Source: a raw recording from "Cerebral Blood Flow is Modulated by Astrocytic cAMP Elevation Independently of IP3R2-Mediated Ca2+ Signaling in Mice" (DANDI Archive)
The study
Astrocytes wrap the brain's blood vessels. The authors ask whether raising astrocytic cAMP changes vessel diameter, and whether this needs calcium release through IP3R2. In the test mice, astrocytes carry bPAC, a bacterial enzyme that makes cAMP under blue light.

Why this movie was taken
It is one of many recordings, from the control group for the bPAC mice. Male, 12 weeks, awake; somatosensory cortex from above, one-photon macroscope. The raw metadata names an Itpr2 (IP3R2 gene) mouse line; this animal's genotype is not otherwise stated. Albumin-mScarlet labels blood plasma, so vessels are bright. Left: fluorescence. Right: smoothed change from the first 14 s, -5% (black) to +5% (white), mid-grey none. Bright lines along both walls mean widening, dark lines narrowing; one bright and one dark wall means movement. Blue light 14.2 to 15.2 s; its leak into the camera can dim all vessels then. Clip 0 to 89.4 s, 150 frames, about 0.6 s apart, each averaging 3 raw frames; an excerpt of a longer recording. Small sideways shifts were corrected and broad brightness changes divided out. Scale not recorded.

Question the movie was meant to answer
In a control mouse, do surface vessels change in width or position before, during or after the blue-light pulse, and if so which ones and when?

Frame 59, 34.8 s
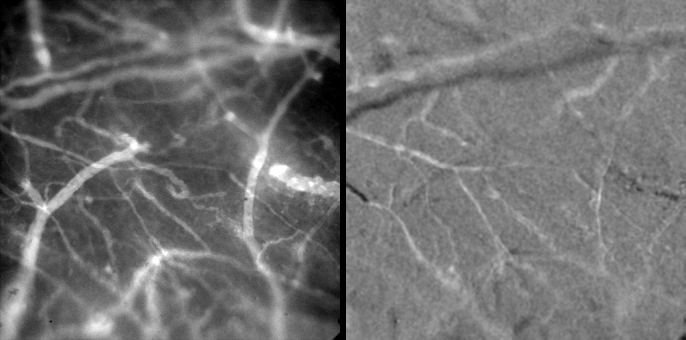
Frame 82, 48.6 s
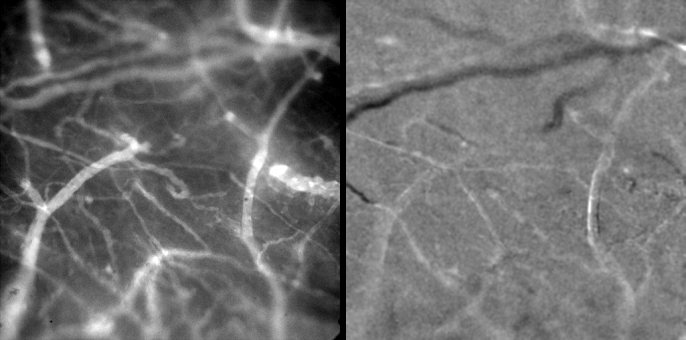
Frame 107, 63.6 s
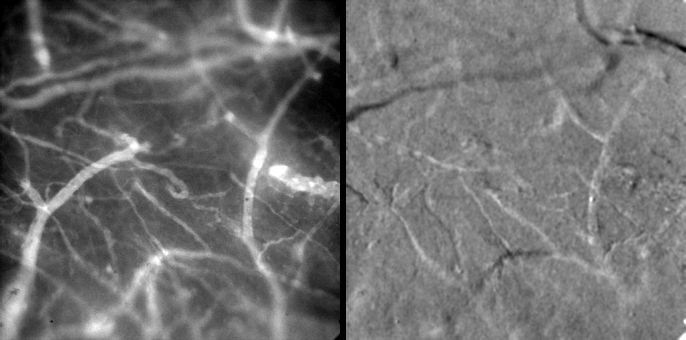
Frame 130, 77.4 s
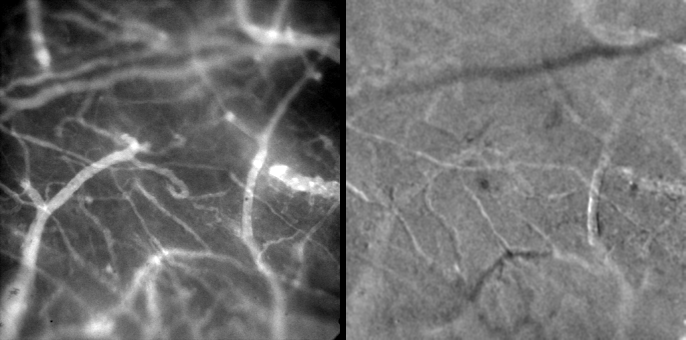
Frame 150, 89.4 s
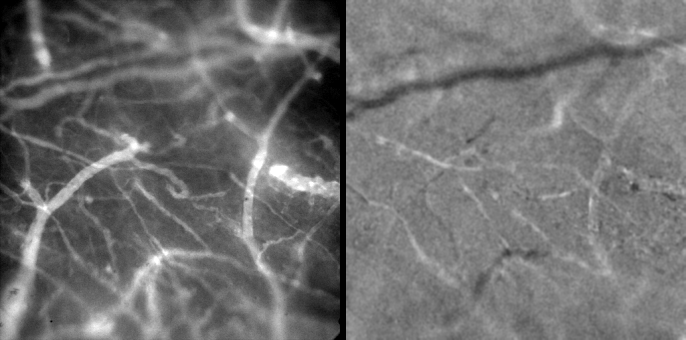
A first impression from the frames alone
Side-by-side plasma-rich and red-cell-rich lanes, each apparently fed by a different tributary. Seen: the left end is a Y with an upper and a lower limb that change separately. At 61.2 s only the upper limb is bright. At 25.2 and 37.8 s mainly the lower-left stub is dark. At 55.8 s the lower stub is dark while the rest is bright. At 68.4 and 84.0 s two bright limbs merge. At 86.4 s a dark upper lane runs beside a bright lower lane. In the kymograph many flashes sit in the upper part of the lumen, then reach the lower part where the dark phases lie. Established: flow in small veins is laminar, and streams from different tributaries can run side by side unmixed, as in retinal vein angiography. Inference: this is a vein draining rightward, and each flash is a change in one tributary's plasma to red cell ratio. The notes treated the lumen as one signal. Sideways movement also gives paired bright and dark bands, but explains single-limb changes less well.

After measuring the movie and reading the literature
Two tributaries keep separate lanes in one vein
In one awake mouse, where two small surface brain vessels join, brightness changes from each one stay mainly on its own side of the shared vessel, probably because blood from the two mixes only slowly.

Limits first: this is one mouse. Red cells were not labelled and depth was not resolved, so plasma-to-cell ratio and a single merged lumen are inferences. The cause of the flicker is untested.

Blood in small veins flows in smooth layers, so streams from two tributaries should run side by side. In the main movie they appear to. The two limbs of a Y change largely independently (r = 0.31), and every time the reader named fits. Whenever the limbs clearly disagreed, the matching side of the trunk was the brighter: 56 of 56 frames, in 28 runs. When they had opposite signs, both lanes followed their own limb in 15 of 19 frames. With the other limb held constant, the upper limb does not affect the lower lane (-0.06), but the lower limb does reach the upper lane (0.62), so separation is incomplete. The relation is the same before the light pulse and later, so light is not its cause.

The pattern travels rightward in the upper lane: 24 of 24 resolved events begin at the left, 17 being too fast to order. The lower lane is less clear, 6 of 8 with 20 unresolved, and its lag is not monotonic. Lane separation halves by about 105 px, ten vessel widths, and is barely detectable at 205 px.

Movement explains 24% of the lane difference, but the limbs explain 76% of what remains. Unrelated vessel pairs reach R2 0.49 against 0.79, showing some shared rhythm. Averaging three raw frames blurs the fronts and the 5 Hz sampling could alias the 0.24 Hz rhythm; neither, nor excerpting, would sort signals by side. Projection could make two adjacent vessels look like one; trunk width and blending argue against that only moderately.

Of five other movies, one shows lanes clearly, a second field of the same mouse: 69 of 77 discordant frames agree. Flow direction there is unresolved, and coefficients change sign downstream. Four other mice flicker far less; two give marginal fits, one none, and one a same-sign response resembling movement.

The source paper could not be opened; its record concerns diameter. The nearest paper opened, PMC6941945, reports unmixed red-cell streams after confluences in microchannels, and PMC4735796 simulates merging streams. The physics is expected. What remains new is natural flicker tracing tributary lanes in a living brain vessel, shown at one junction and supported at a second in the same animal.

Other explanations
1. Sideways movement, about 3%. The fitted centre tracks the lane difference (r -0.74 to -0.96), and a window containing the vessel shows shift correlation 0.7; both can come from uneven brightness in a still vessel. Motion explains 24% of the lane difference, but limbs still explain 76% after its removal, and lanes are positively correlated (0.48-0.89).
2. Two separate vessels side by side or overlapping in the projection, about 8%. Blending and width argue against; the one-photon image has no depth, so not excluded.
3. Independent width changes of each limb as sole cause, about 4%. Delayed, part-way fronts argue against. Trunk FWHM varied 0.3-0.6 px, limb width over time was not measured.
4. Heartbeat aliasing: may create the 0.24 Hz peak (5 Hz raw), cannot assign a signal to a lane.
5. Display, baseline or averaging artefact: under 1% for lanes. Averaging 3 frames blurs fronts and makes most transits unresolvable; clipping the excerpt cannot sort signals by side. The baseline sets what counts as zero, but covariances do not depend on it.

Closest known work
Nearest: PMC6941945 (opened in passages). Red cells in a microfluidic network: skewed or bimodal profiles after a confluence are attributed to joining channels of low and high hematocrit and to lack of mixing. Same: lanes set by tributaries. Left as new: a living brain vessel, alternating signals over time from each tributary, no dye bolus.
PMC4735796 (passages): 2D simulation of diverging and converging vessels, with merging streams and a cell-free region at the confluence. No tributary signals in time.
PMC6750893 (passages): mouse cortical capillaries, unequal inflow velocities at convergences and hematocrit heterogeneity. No lanes.
PMC4332216 (opened by word search): transcranial pial imaging; nothing relevant in the passage returned.
Laminar venous filling in retinal angiography is established knowledge recalled, not tested: the search returned no paper on it.

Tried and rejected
- Movement as cause: removed by regression, limbs still explain 76%.
- Shifted signals and unrelated vessel pairs: worse, though pairs reach 0.49.
- 'Fronts always start at the left': replaced by counts; true for 24 of 24 resolved upper-lane events, 6 of 8 lower-lane.
- Flow speed: dropped. Lag rises fast, then hardly at all; 0.6 s frames.
- Lane boundary as a flow readout: sd 1.1 px in 35 frames, 30 upper-bright; too one-sided.
- Third tributary in rec_16130377: map contaminated.
- Long lanes (240 px) in rec_16130377: dropped, because sign and lag are inconsistent downstream.
- Ten searches: none of the titles and abstracts returned described tributary-specific lanes in brain veins.

